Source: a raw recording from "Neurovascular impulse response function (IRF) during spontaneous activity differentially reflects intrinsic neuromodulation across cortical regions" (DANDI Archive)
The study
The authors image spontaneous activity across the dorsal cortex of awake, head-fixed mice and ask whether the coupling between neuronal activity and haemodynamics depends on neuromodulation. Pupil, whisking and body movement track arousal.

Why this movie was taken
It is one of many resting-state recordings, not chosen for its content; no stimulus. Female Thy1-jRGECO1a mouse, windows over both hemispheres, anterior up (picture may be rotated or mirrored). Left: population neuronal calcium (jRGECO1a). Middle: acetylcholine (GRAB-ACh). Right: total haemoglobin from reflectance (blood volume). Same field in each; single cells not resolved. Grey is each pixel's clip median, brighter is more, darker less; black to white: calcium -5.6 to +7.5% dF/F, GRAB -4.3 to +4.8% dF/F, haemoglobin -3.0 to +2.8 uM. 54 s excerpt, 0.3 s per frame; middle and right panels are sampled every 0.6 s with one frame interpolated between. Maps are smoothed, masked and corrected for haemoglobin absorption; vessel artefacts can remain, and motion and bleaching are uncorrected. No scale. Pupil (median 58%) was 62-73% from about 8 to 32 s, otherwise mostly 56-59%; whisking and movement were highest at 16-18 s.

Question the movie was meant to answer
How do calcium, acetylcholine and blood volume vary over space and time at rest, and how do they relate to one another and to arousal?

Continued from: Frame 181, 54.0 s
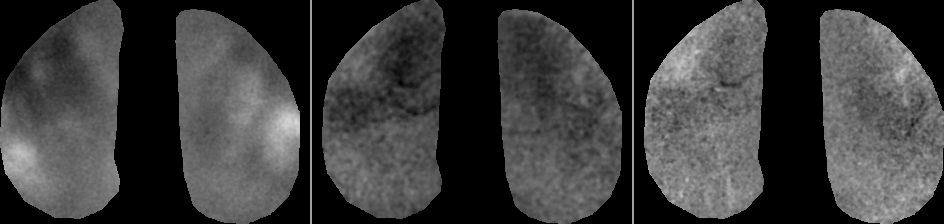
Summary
Pyramidal populations in both hemispheres alternate between synchronous firing and near-silence, often within 0.3 to 0.6 s. Mirror-image regions often fire together (1.5 to 2.1, 14.1 to 14.4, 19.8, 36.0, 51.0 s), probably through callosal or shared thalamic drive. Medial areas are paired most tightly (correlation about 0.9 between sides) and lateral areas least (as low as 0.3); one side can burst while the other is suppressed (6.6, 21.0, 45.0 s), so local networks also set the timing. Activity also shifts between lateral and posterior cortex, with broad posterior surges at 7.5, 9.6, 10.8 and 38.1 s and a cortex-wide lull at 46.5 to 47.1 s.

Blood volume often rises locally about 1 to 1.5 s after firing (3.0 to 3.6, 9.0, 36.9, 52.2 to 52.8 s), as expected if arterioles dilate. Broader swings are superimposed: medial vessels lose blood from about 9.6 s and refill by 15.0 s, and haemoglobin is low almost everywhere at 20.1 s.

GRAB-ACh changes mostly in hemisphere-wide pulses of a few seconds or less: 7.8 and 9.6 to 11.4 s as the pupil enlarges, 16.8 and 18.0 s near peak whisking, 28.8, 37.8 to 40.2, 43.2 and 49.8 s. Most accompany body movement or whisking, which fits basal forebrain release, but many swings carry vessel patterns showing contamination.

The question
The movie answers this partly. Calcium is patchy and fast, GRAB-ACh broad, and blood volume both local and global. With the shared global signal removed, local calcium leads blood volume by 0.6 to 1.8 s, most strongly by 1.2 to 1.5 s. Acetylcholine follows movement better than pupil size: over 2 s averages it correlates about 0.7 with body movement, 0.6 with whisking and 0.4 with pupil. This explains why it falls at 20.4 to 21.6 s, when the pupil is large but the mouse is still, and peaks at 43.2 s, when the mouse moves with a near-median pupil. Cholinergic axons in other work follow both pupil and whisker movement (PMC10238096). GRAB-ACh also correlates about 0.7 with haemoglobin, and haemodynamic signals account for much of GRAB responses elsewhere (PMC12119086); after removing the part that scales with haemoglobin here, movement and pupil links remain (about 0.5 and 0.6). One pupil dilation, a few movement bouts, motion and crosstalk still prevent a test of whether acetylcholine changes the coupling.

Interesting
1. Lateral networks repeatedly switch from deep silence to strong bursts (20.7 to 21.0, 51.6 to 52.2 s), sometimes on one side only. These could be local down-states ending in rebound, even in an aroused mouse. I am confident of the switching, less so of the mechanism. Recording laminar spikes and interneurons, and silencing the opposite cortex, would separate local from callosal control.

2. Converging medial vessels empty from about 9.6 to 14.4 s, around the movement at 8 to 12 s, and from 18.6 to 19.8 s tissue loses blood before they do. They may be draining veins, which lose haemoglobin early in locomotion elsewhere (PMC11931294). Here the loss outlasts the movement and does not recur in the bouts at 28 to 30 and 42 to 44 s, so movement alone is not enough; confidence is moderate, and brain displacement could contribute. Two-photon measurement of vessel diameter and flow, with motion tracking, would test this.

3. Bursts evoke unequal blood responses. Firing sustained for about 0.9 s (36.0 s) brings a clear local rise, whereas one-frame bursts between deep silences (21.0, 52.2 s) bring almost none, as if vessels sum activity over about a second. The anterolateral response after the brief 51.0 s burst and the weak one after 18.0 to 18.6 s do not fit, so vascular state or noradrenaline might also set the gain. Confidence is low because few events overlap. Regressing responses on calcium history across many sessions, then blocking adrenergic or muscarinic receptors, would test it.

